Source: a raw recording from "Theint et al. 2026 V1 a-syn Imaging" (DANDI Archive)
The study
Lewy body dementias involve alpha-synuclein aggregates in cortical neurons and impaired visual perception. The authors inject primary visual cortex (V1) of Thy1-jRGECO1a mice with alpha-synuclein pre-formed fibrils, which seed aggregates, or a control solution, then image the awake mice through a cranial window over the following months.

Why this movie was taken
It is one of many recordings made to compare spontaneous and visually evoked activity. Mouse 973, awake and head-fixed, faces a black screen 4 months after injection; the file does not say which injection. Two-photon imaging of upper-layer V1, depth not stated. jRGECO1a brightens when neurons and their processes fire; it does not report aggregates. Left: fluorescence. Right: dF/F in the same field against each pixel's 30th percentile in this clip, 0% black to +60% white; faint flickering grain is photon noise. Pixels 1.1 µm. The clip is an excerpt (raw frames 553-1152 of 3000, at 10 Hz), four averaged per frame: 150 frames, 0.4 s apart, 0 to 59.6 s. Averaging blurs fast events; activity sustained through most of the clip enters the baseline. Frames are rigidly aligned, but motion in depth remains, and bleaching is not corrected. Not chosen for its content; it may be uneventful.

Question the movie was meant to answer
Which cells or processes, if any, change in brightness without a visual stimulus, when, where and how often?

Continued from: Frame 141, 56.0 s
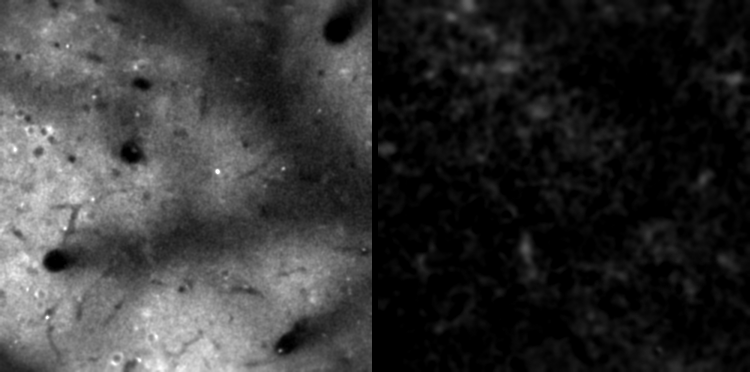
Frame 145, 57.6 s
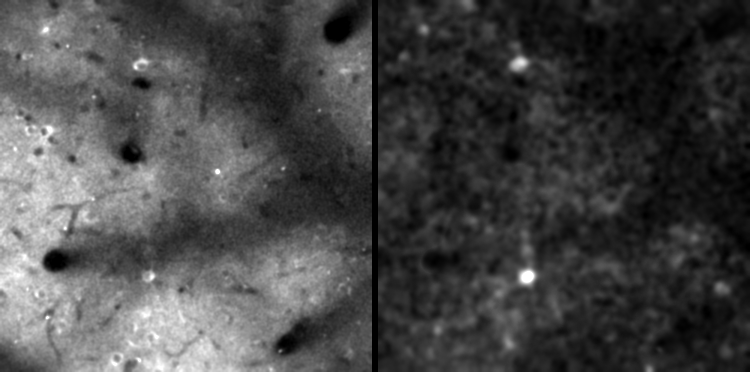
The neuropil turns from near silence to a broad rise, and a neuron below the broad vessel shadow lights up with it, probably through renewed shared input. Diffuse signal sinks almost to its floor by 56.8 s, then rises across most of the field at 57.2 s and further at 57.6 s, weakest toward the upper right.

The neuron's body, inconspicuous at 57.2 s, exceeds +120% within 0.4 s, with a faint beaded process leading up from it. That process lies where the spindle-shaped element was seen at 56.0 s and again at 57.2 s, so the element is probably part of this cell's dendrite. A burst of spikes would fill body and dendrite with calcium. The same cell gave a smaller response at 8.0 s, and so large a jump while nearby capillaries persist is unlikely to come from refocusing.

The ring above the small upper vessel, last active at 33.6-36.0 s, brightens at 57.2 s and more at 57.6 s, together with the neuropil, so it probably fired with the same input. Landmarks move slightly as the rise begins, so a small contribution from movement remains possible.

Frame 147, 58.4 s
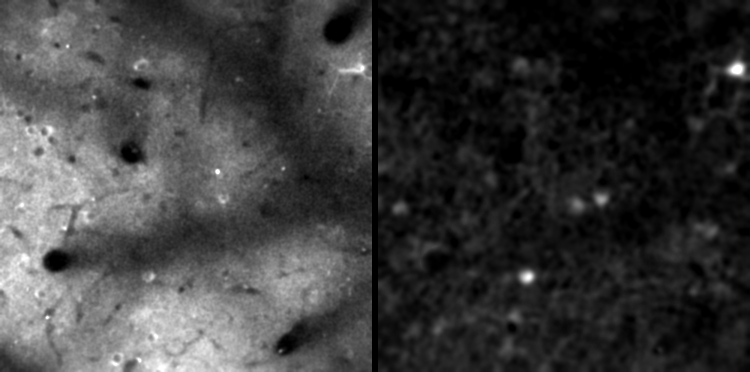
Separate neurons now dominate as the neuropil rise stays high through 58.0 s and roughly halves by 58.4 s, probably through subsiding input. The neuron below the broad vessel shadow climbs further, to at least +150% at 58.0 s, and is about half that at 58.4 s, strengthening the case for a burst of spikes. Its beaded dendrite is lost first, which fits faster calcium clearance from a thin process.

The neuron just below the brightest punctum fires strongly again at 58.0 s, with a weaker neighbour, and both are fading by 58.4 s. The ring across the vessel shadow stays quiet meanwhile. The ring above the small upper vessel also fades, yet keeps its outline, favouring calcium clearance over loss of focus.

A neuron near the right edge, below the upper-right vessel, jumps past +60% at 58.0 s and is stronger at 58.4 s against the falling neuropil, with branching processes, probably dendrites, visible in the fluorescence itself. Its elongated body was visible before, so firing is the better explanation than refocusing.

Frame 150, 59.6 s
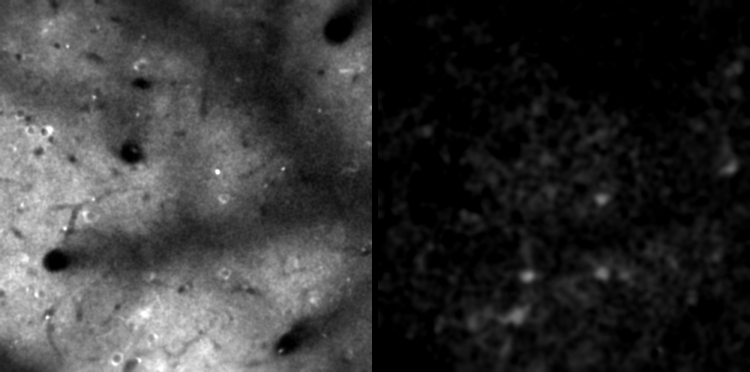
Separate neurons keep firing in turn over modest neuropil as the clip ends. The neuron below the broad vessel shadow stays bright through 59.2 s, nearly 2 s in all, with a small second rise at 59.2 s. That is far longer than jRGECO1a needs to decay, so it probably kept spiking, and it weakens by 59.6 s. To its right, the ring that was raised at 0.0, 4.4 and 29 s is faint at 58.8 s, peaks at 59.2 s and roughly halves by 59.6 s, a typical transient. The neuron below the brightest punctum rises once more at 59.2 s.

The right-edge neuron declines over about a second, together with its processes, supporting a decaying transient. Toward the lower left, the neuron with a long process that was active at 34.4 s is raised again at 59.2-59.6 s, and the compact-ended process beside it, seen near 5 and 55 s, is faintly raised at 59.2 s.

Over this minute, spontaneous activity is mostly sparse, staggered and repeated in a few cells, with intermittent neuropil rises accompanied at times by slight movement. None of this reveals which injection the mouse received.

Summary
In awake V1, neurons receive recurrent cortical, thalamic and brain-state input even before a black screen; spikes admit calcium, which brightens jRGECO1a. Over this minute, activity was mostly sparse and staggered over low neuropil. The neuron below the brightest punctum responded most often, around 2.8, 4.4-4.8, 6.0, 8.4, 13.6-15.6, 26.4, 28.0, 31.2, 38.0, 58.0 and 59.2 s. The strongest transients, above +100%, came from a ring above the middle left-hand vessel at 22.0 s, with smaller ones at 52.0 and 55.2 s, and a neuron below the vessel shadow at 57.6-58.0 s. Two neighbours by the capillary branch alternated: one at 21.2, 24.0 and 46.8 s, a star-shaped one at 18.0, 31.2 and 50.8-51.6 s. One left-edge cell flared at 9.6 and 54.0 s, another at 50.8 and 55.6 s. A lower-edge cell was active around 26-31, 35.6, 40.4 and 44.0 s. Probable dendrites often filled with their cell bodies. Neuropil rose broadly around 4.0-4.4, 6.4, 44.4, 54.8-55.6 and 57.2-58.0 s, probably through shared input. Slight movement accompanied some of these moments, but capillaries and inert puncta stayed in view throughout.

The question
Largely answered for this clip. Individual neurons and probable dendrites change without a visual stimulus, typically for about 1-2 s, scattered across the field; many respond once to three times in the minute, and one at least eleven times. Most are secure as calcium signals, because nearby capillaries and puncta keep their contrast within about 5%, neighbouring cells change independently, and jRGECO1a decays fast enough (half-decay 0.11-0.18 s in anaesthetized Thy1 mice, PMC6181368) for a cell to fade within one or two frames. A quiet cell can sink into the neuropil without leaving focus. Exact spike counts and rates are not available: averaging merges bursts, the display clips at +60%, and small depth movements remain, clearest at 44.4-45.6 and 53.6-54.4 s. Resting brightness did not fall over the minute, so bleaching is not an evident problem. One mouse with unknown injection cannot show an effect of aggregates.

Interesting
1. A few neurons recur while many visible rings stay quiet. The neuron below the brightest punctum and the ring about 80 µm away across the vessel shadow were raised together at 0.0, 4.4 and 59.2 s, but separately at 28.0 and 29.2 s, which a common shift in depth would not produce. A more excitable or strongly driven subset is plausible. Confidence is high for recurrence, low for cause. Repeated imaging across days with a calcium-independent label would test it.

2. Dendritic signals sometimes differ from those of the body. A long straight process lit up at 13.6 and 15.6 s, and a slender one at 0.0, 4.8 and 16.0 s, without a traceable body; dendrites faded before their bodies near 24.4 and 58.4 s. The first two may belong to deeper cells, since layer 5 tuft signals in V1 are usually coupled to the soma (PMC6974354); local dendritic spikes are an alternative, and faster clearance from thin processes could explain the fading. Confidence is low; fast two-plane imaging of sparsely labelled cells would help.

3. Neuropil rises and movement partly dissociate. At 44.4 s both appear together, but the displacement persists to 45.2 s while the neuropil falls, and the displacement around 53.6-54.0 s comes before the neuropil rises. Arousal or body movement might recruit cortical input and also shift the tissue. V1 neuropil is known to fluctuate coherently over at least 200 µm (PMC5519560). Confidence is moderate that the rises are mainly neural, low for their source. Recording locomotion and pupil size alongside a static reference fluorophore would separate these.

